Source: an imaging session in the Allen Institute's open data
# Inhibitory cells in visual cortex track where the stripes are, and running reverses the signal for vertical ones

Cortical inhibitory neurons are often described as averagers: they pool their neighbours' activity and return inhibition that says little about the image. In this mouse most of them did fire together when a picture changed, but they also carried its detail. While a motionless horizontal grating stayed on the screen, more than half of them signalled which of two versions of it was showing, although the versions had the same orientation and the same meaning in the task.

This signal also did something odd. For horizontal stripes it held steady through an hour of drinking, sitting and running. For vertical stripes it was weaker, and it usually turned over when the mouse ran, so that cells preferring one version at rest preferred the other on the move. The likeliest cause, which could not be checked here, is a sideways shift of the eyes. If so, what looks like a change of tuning with brain state is really a faithful report of a changed retinal image.

## The circuit and the experiment

The upper layers of primary visual cortex contain several families of inhibitory interneuron. From other work, parvalbumin cells mainly inhibit the bodies of excitatory cells, somatostatin cells inhibit dendrites, VIP cells inhibit other interneurons, and neurogliaform cells spread slow inhibition near the surface. Here a calcium indicator, jGCaMP8s, was targeted to all inhibitory cells, so the families were recorded together but cannot be told apart.

The session followed 763 interneurons in a five-month-old female mouse. They lay in eight planes, each 400 µm wide, at nominal depths of 48 to 280 µm, and were imaged about 11 times a second. Activity is given as ΔF/F, the percentage rise in fluorescence over a cell's baseline.

The mouse was at the first stage of learning to lick for water when a picture changes. A static, full-screen grating stayed on, with no blanks, for a median of 10 s and then turned by 90°. Four gratings were used, in 278 presentations. In the published protocol each orientation comes in two phases, with a black-white edge centred on the screen (Groblewski et al., 2020, PMC7324787). I therefore treat the four as two horizontal and two vertical gratings, A and B, with black and white bars exchanged within each pair. That reading, and which pair is vertical, rest on the protocol and the usual angle convention, because the images themselves were not available.

The mouse had partly learned the rule. In its best stretch, between minutes 10 and 35, it answered 71% of changes, against 28% expected from its spontaneous licking. Over the whole hour it earned water on 96 of 264 changes, with a median reaction time of 0.61 s; 14 other changes brought free water. In the last ten minutes it earned none and spent most of the time running.

## For horizontal bars, position matters more than orientation

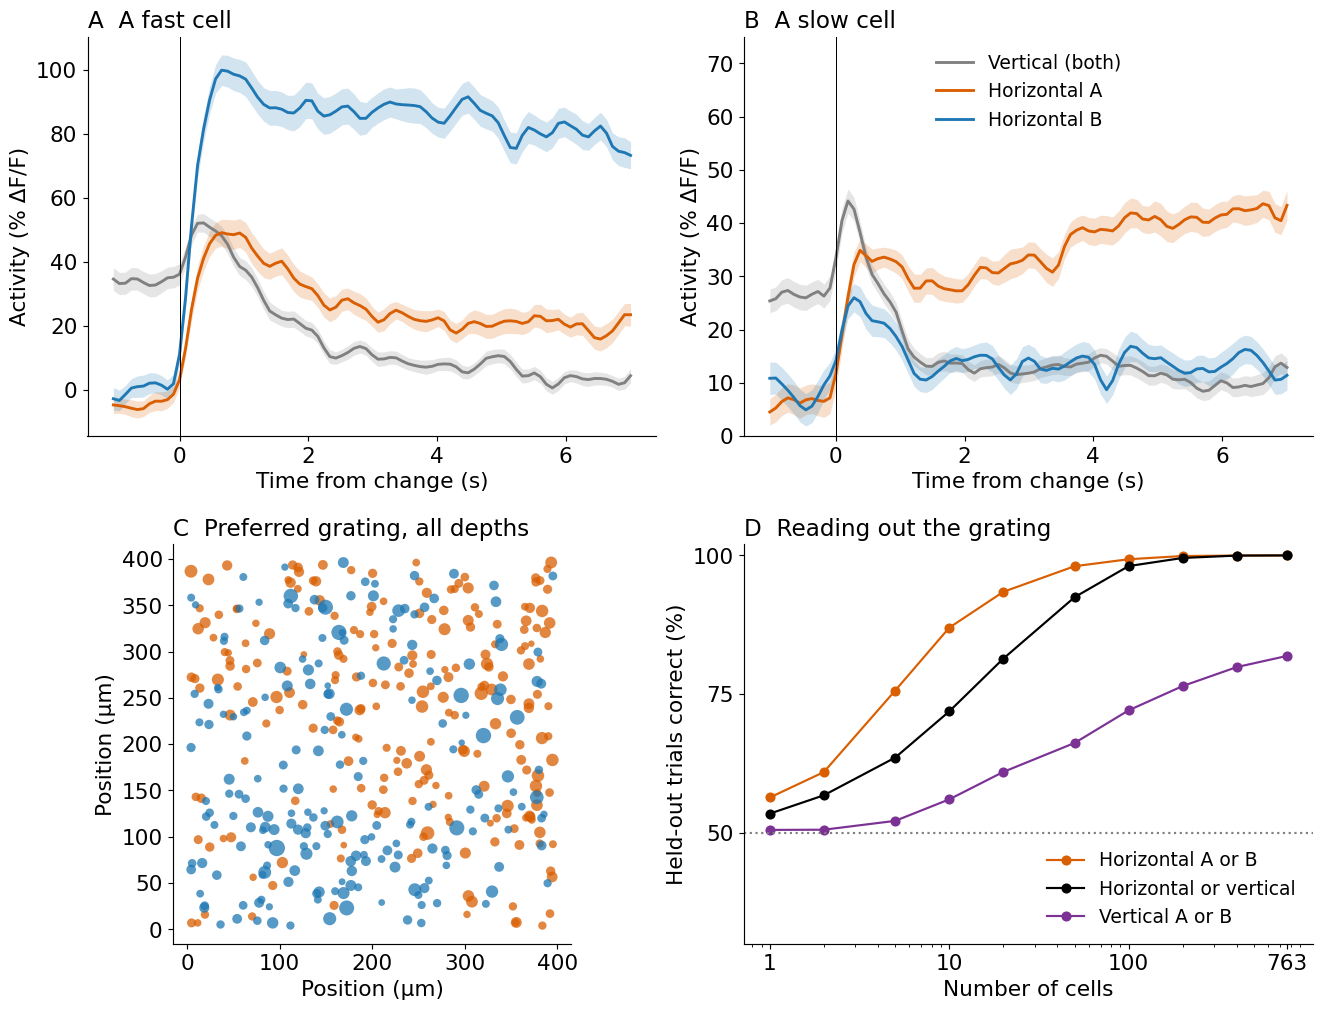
*A, B: two strongly selective cells (mean and standard error). C: cells that prefer horizontal A (orange) or B (blue); larger dots mean stronger preference. D: accuracy of a linear readout from randomly chosen cells.*

Two to six seconds after a change, 435 cells (57%) distinguished the two horizontal gratings, after allowing for running, licking and time in the session. Shuffled labels gave fewer than one such cell on average. The typical difference was 14% ΔF/F, as large as the response to the change itself. The cells split almost evenly, 229 for A and 206 for B, so the population's mean activity did not differ between the two.

Fewer cells, 319 (42%), distinguished horizontal from vertical, although it was a change of orientation that earned water. With only two bar positions tested, some of these may be sensing position too. Ten random cells identified the horizontal version on 87% of held-out trials, orientation on 72%, and the vertical version on only 56%. About 20 cells were needed to reach 93% for the horizontal version, and about 50 for orientation. Orientation selectivity was commoner deeper down, rising from 31% of cells in the top three planes to 60% in the bottom two. Selectivity for bar position was about equally common at both levels (56% and 60%).

The signal lasted. A readout built on the first seconds of other trials identified all 19 horizontal gratings that were still on screen 20 to 22 s later. It was also stable across the hour: 90% of cells selective in the first half of the trials kept their preference in the second, and preferences correlated at 0.84 between halves.

Stray light from the screen would push all cells the same way, so it cannot explain opposite preferences in neighbours. Nor does the glow of the surrounding axons and dendrites, the neuropil, explain them. A similar number of cells were selective with no neuropil correction, and a quarter of the selective cells opposed their own surroundings.

Preferences were mixed locally but leaned across the tissue. The share favouring A rose from 20% to 71% over about 300 µm, with the same direction of slope in all eight planes. The neuropil had the same slope, and removing each cell's neuropil signal statistically erased it, so this map cannot be credited firmly to the cell bodies.

The probable mechanism is simple. This patch of cortex sees a small part of the screen, and exchanging the bars turns light to dark there. Mouse visual cortex is known to contain domains dominated by light-driven or dark-driven responses (Tring et al., 2022, PMC9072422). An interneuron whose inputs lean one way would report the brightness or edge polarity at its own spot, and the slope across the tissue may be the imprint of a bar on the cortical map of space.

## Running reverses the preference for vertical bars

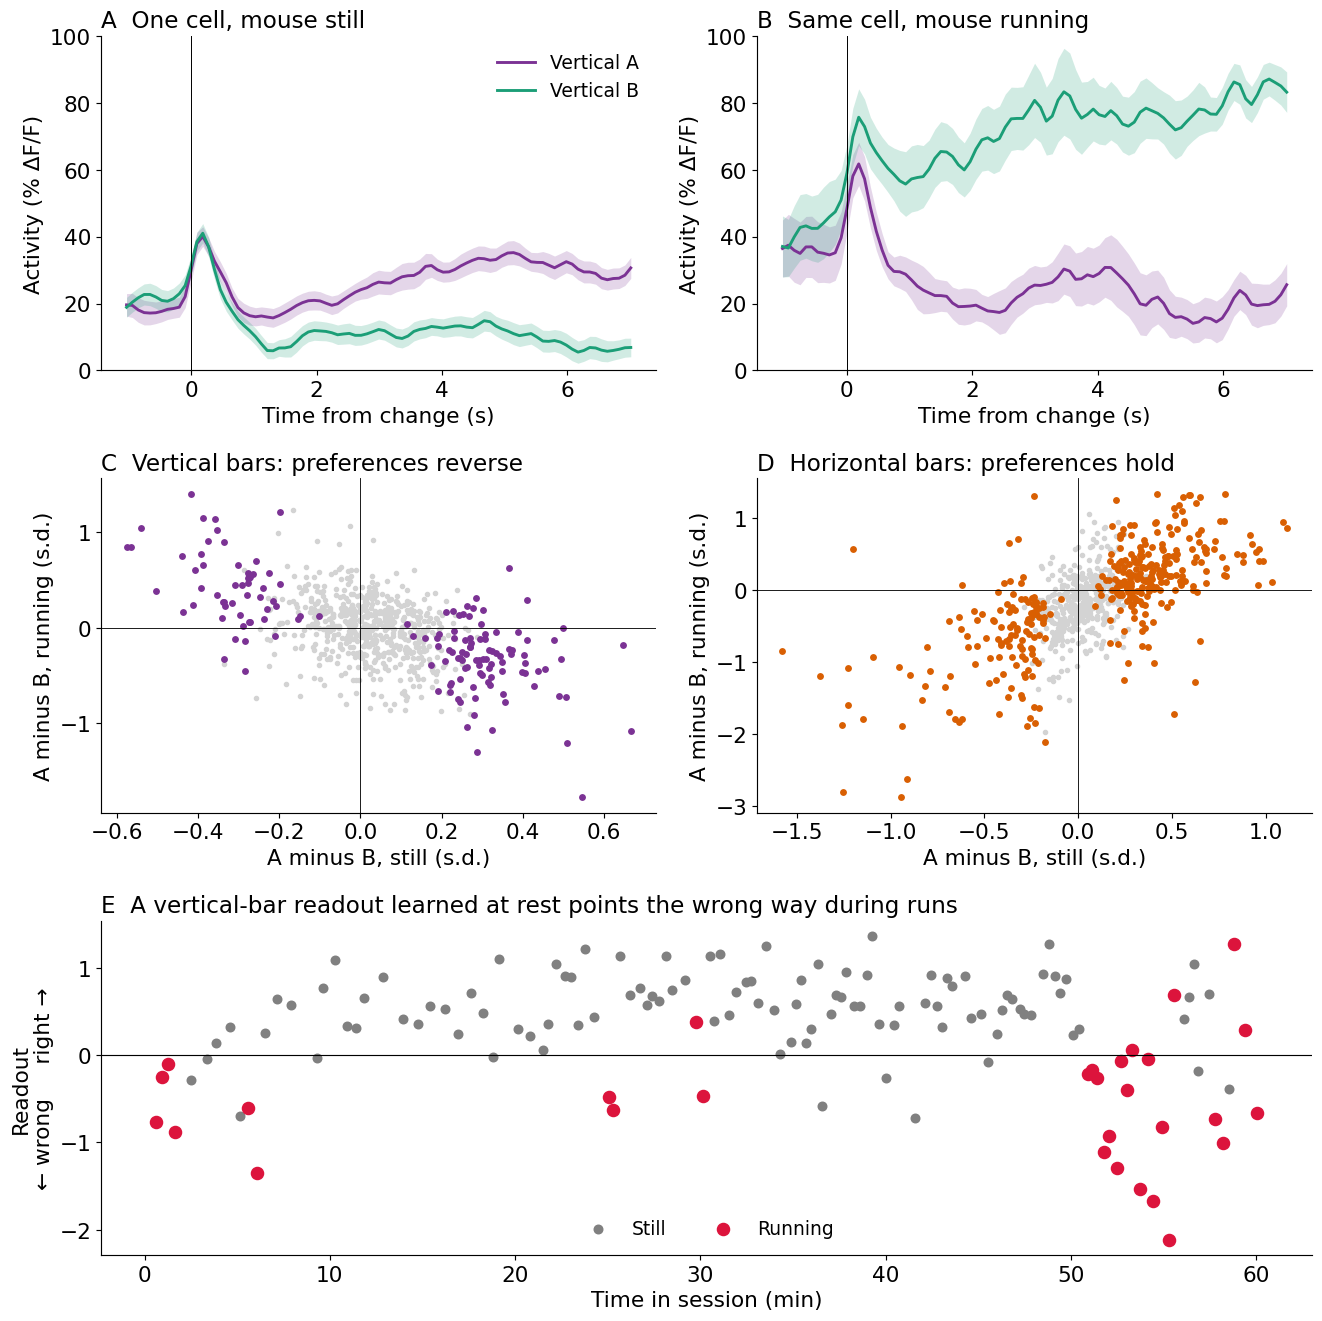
*A, B: one of the clearest reversing cells. C, D: every cell's preference at rest and during running, in units of its own standard deviation; coloured cells were selective at rest. E: each dot is one vertical grating.*

Taken over the whole session, the two vertical gratings seemed nearly interchangeable: only 23 cells told them apart. Much of that was cancellation. When the mouse sat still, 149 cells (20%) distinguished them. When it ran faster than 5 cm/s, 131 of those 149 (88%) leaned the opposite way. Forty-seven cells were significantly selective in both states, and all 47 reversed.

Across all cells, vertical preferences at rest and during running correlated at −0.52 (p = 0.007 against shuffled trials). Horizontal preferences correlated at +0.64, and 83% of the cells selective at rest kept their sign.

A readout trained at rest identified the vertical version on 93 of 104 held-out resting trials, but on only 5 of 30 running trials, far below chance. The information was still present, since a readout trained during running scored 27 of 30. For horizontal bars the resting readout never failed: 105 of 105 at rest and 31 of 31 during running.

Slow drift does not account for this. The readout was wrong on 9 of 10 trials in the short runs of the first half hour and on 16 of 20 in the final runs, and it largely recovered between runs. The reversal was as strong in uncorrected fluorescence. High activity alone was not sufficient either. In the quarter of resting trials with the most activity, about as much as in the early runs, the readout weakened but did not reverse: it was right on 19 of 26, against 74 of the other 78. Brain movement and a general change in gain offer no reason to invert one orientation and spare the other.

A sideways shift of gaze does. Head-fixed mice are known to move their eyes mainly horizontally, in steps averaging 10 to 20° (Meyer et al., 2020, PMC7284311). Such a shift slides horizontal bars along their own length and changes nothing. It carries vertical bars across a receptive field, and a shift of about one bar width exchanges black for white. My guess is that this mouse held its eyes in a different position when it ran. Smaller eye movements at rest would also explain why the vertical signal was weaker even then. No eye record was available, and the result rests on 30 running trials. The prediction is clear, though: sorting trials by eye position should remove the effect of running.

## A shared burst already carries bar position

The first response to a change was nearly universal. In all, 654 cells (86%) were excited and 32 (4%) suppressed. Of the excited cells, 99% rose on average for changes in both directions. Their median response was 14% ΔF/F. The population peaked about a quarter of a second after the change and, when the mouse did not respond, was back at baseline in about a second.

Cells brightened in a repeatable order. Among 520 strong responders, the median time to half of the peak was about 0.09 s, and the middle 80% lay between 0.05 and 0.16 s. The order correlated at 0.74 between separate sets of trials, though it spans only about one imaging frame and may partly reflect how each cell handles calcium. It had little to do with depth, as every plane's median fell between 0.08 and 0.11 s.

The burst was not blind to the image. In the first half second about a fifth of the cells already distinguished the horizontal gratings, nearly always with the preference they showed later. All cells together identified the version on 96% of trials within the first 0.3 s.

The difference in fluorescence then kept growing after the burst had faded. In the 167 most selective cells it took about 0.9 s to reach half its final size. About a third of them got there within 0.5 s, while more than a quarter needed over 1.5 s. Thirty random cells read the version correctly on 86% of trials in the second after the burst, and on 95% four seconds later.

Much of this growth may be calcium accumulating during steady firing. The difference was also slow to fade, taking 0.5 s to halve once the grating was replaced, and cells that built it slowly tended to lose it slowly. If calcium clears with a time constant of 0.5 to 1 s, the difference in firing had already reached about 60 to 100% of its final size during the burst.

A likely account is that a full-screen change briefly excites both light-driven and dark-driven inputs, which interneurons pool. The imbalance between those inputs is there from the start and outlasts the volley. Facilitating synapses or recurrent circuits could strengthen it over the following seconds.

## Running lifts most interneurons together

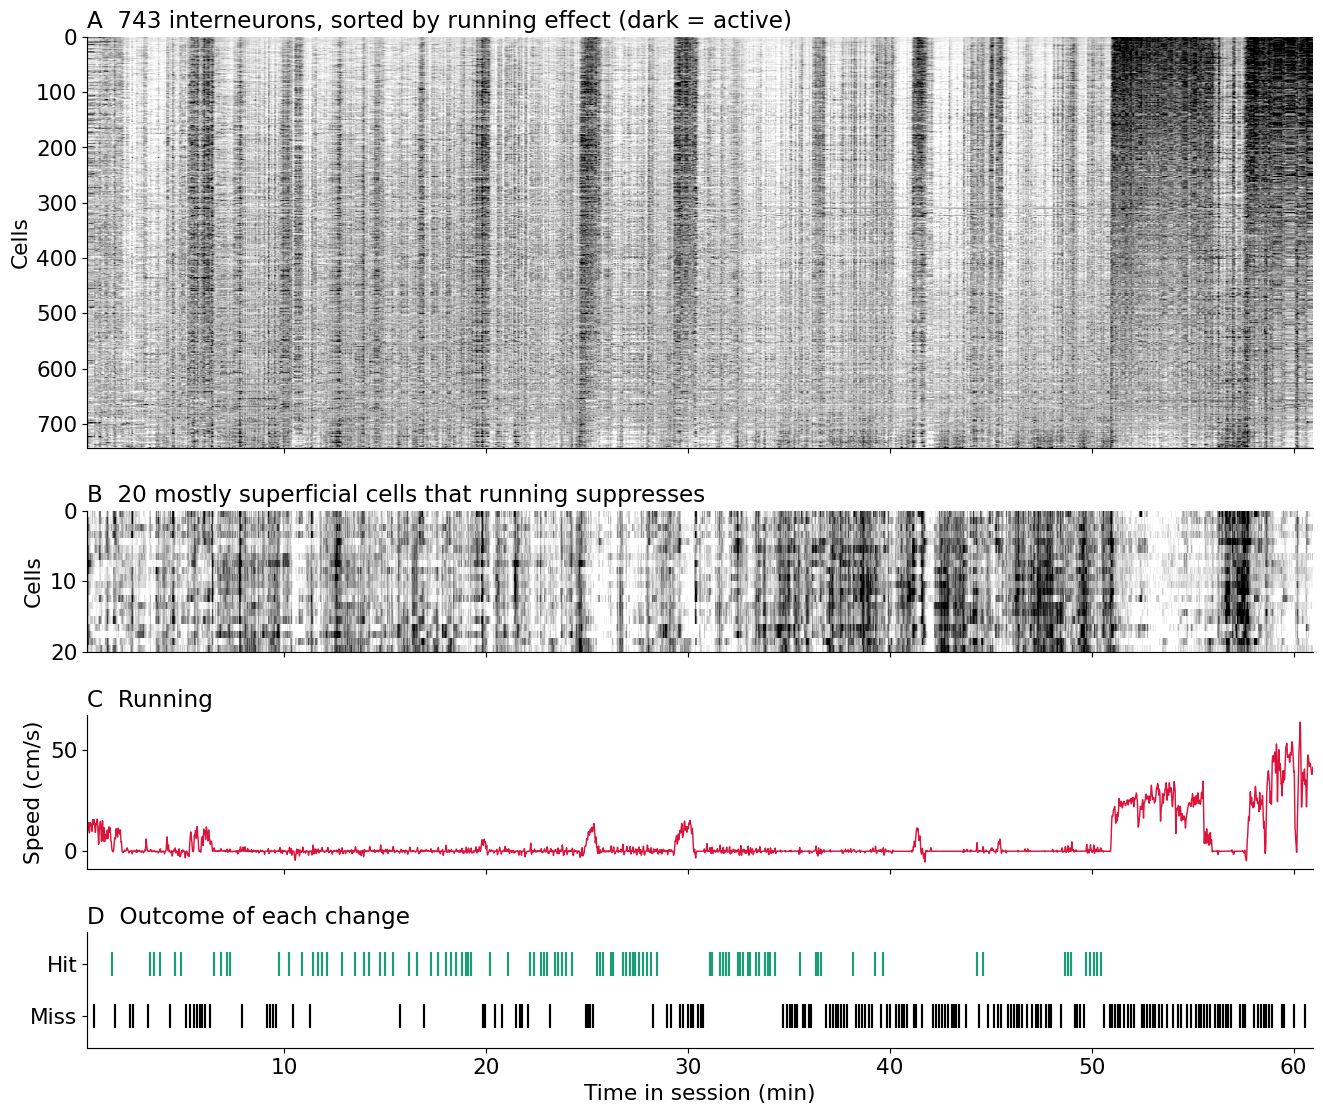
*The whole session. The broad dark bands in A coincide with running. The small group in B follows a different course.*

The largest influence on these cells was the animal's state. Running occupied 19% of the session and raised mean activity from 16% to 53% ΔF/F, more than twice the size of the visual burst. It significantly raised 618 cells (81%) and lowered 27 (4%), judged against time-shifted running records. One shared pattern, which followed running, carried 36% of the second-to-second variance. Five random cells revealed whether the mouse was running with 86% accuracy, and twenty with 91%.

The focal plane drifted by no more than 1.5 µm, and cells' running effects were similar in early and late runs (correlation 0.71). Neuromodulatory input is the probable driver. Other work links each interneuron subtype's response to running with the acetylcholine receptors it expresses (Bugeon et al., 2022, PMC9279161). That study also found putative parvalbumin basket cells to be less active during running in front of a blank screen. Suppression was rare here, perhaps because a high-contrast pattern was always showing.

## A small superficial group follows its own course

Twenty cells were clearly suppressed by running, even in uncorrected fluorescence and while the neuropil around them brightened. Eighteen lay in the top three planes, where they made up 6% of cells. Only 2 of the 451 deeper cells belonged to the group.

They acted as a unit even when the mouse was still. Their pairwise correlation then averaged 0.61, compared with 0.06 between them and other interneurons, and 0.29 among those others. They turned on and off together in episodes lasting up to tens of seconds. They were not cut off from vision or action, since all twenty responded to the change of grating and all rose with unprompted licks.

Their activity went with neglect of the task. In the stationary mouse, the hit rate was 67% when the group was in its quietest third just before a change, and 29% when it was in its most active third. The mean of the other interneurons predicted nothing. But the group grew more active late in the hour, as the mouse gave up, and it added no predictive power once time in the session and recent behaviour were known. It may mark a disengaged state, and nothing here shows that it causes misses.

Their shared depth hints at a cell type, although they form one end of a continuum, and the twenty cells most excited by running were just as tightly coupled (0.62). Bugeon and colleagues found that one neurogliaform subtype and a putative layer 1 VIP type both favour rest over running. Either is a candidate, but that identification is a guess.

## Missed changes still reach these cells

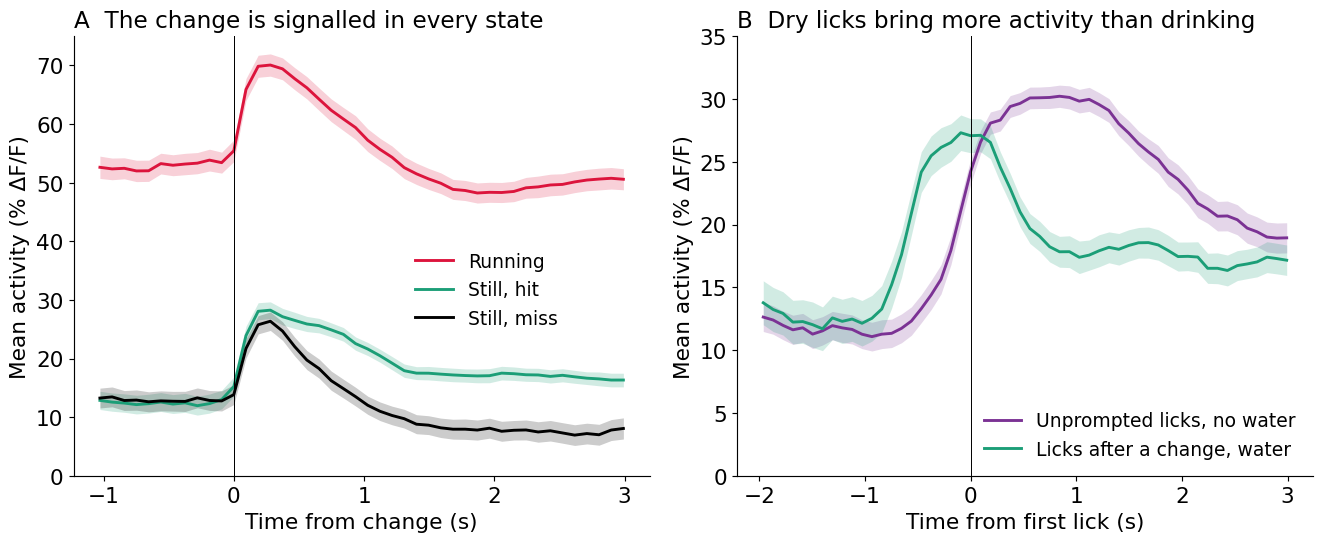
*Mean activity of all cells, with standard errors across trials. In B, the early rise before rewarded licks is the response to the grating change.*

The mouse answered none of the 53 changes that came while it was running, leaving aside those with free water. About three quarters of them fell in the last ten minutes, when it ignored changes even at rest. Yet the burst during running was full-sized, 15.3% ΔF/F on top of the raised baseline.

In the stationary mouse the burst was 14.7% on hits and 12.1% on misses with no licking. That modest advantage for hits was present in the first quarter of a second. It remained after allowing for prior activity and time in the session, and on trials in which the wheel had not yet moved (p = 0.001). An engaged mouse may have a slightly more responsive cortex, or the preparation to lick may already be adding to the burst. The orientation on screen could be read without error on both hits and misses.

At this stage of learning, then, failures come with a slightly weaker visual signal in these cells, but not with its loss. They more probably arise in motivation, or in circuits that turn the signal into a lick.

## Dry licks bring more activity than drinking

The mouse often licked when nothing had changed. In 171 such bouts, 725 cells (95%) became more active, and the population rose by 17% ΔF/F, as much as for a real change. The rise began before the tongue reached the spout, along with a twitch of the wheel. It probably reflects a brief arousal or whole-body movement. An eye movement across the stripes could add to it.

Rewarded licking brought less. From 0.5 to 2 s after the first lick, activity was 6% ΔF/F above baseline in 72 rewarded bouts and 16% above it in dry ones. Yet the mouse licked more than twice as fast when drinking, and moved the wheel about as much. In all, 505 cells were less active with water and only 58 more active. These cells therefore do not simply count licks, and there was no broad excitation by reward.

Two readings remain open. Drinking may be a calmer state than trying and failing. Alternatively, the preceding visual burst may leave the circuit briefly less excitable. Activity dipped by about 5% ΔF/F at the same delay after missed changes, which could cover up to half of the gap.

## What this suggests about the circuit

In this one mouse, on one day, the total amount of inhibitory activity mostly reported that the animal was moving or that the picture had just changed. The distribution of that activity across cells reported something else: the layout of a stationary image, from the first burst onwards and for at least twenty seconds. If these calcium signals translate into transmitter release, nearby excitatory cells receive lasting inhibition that depends on the local image as well as on arousal. Whether training later shifts these cells from bar position towards orientation cannot be learned from a single session.

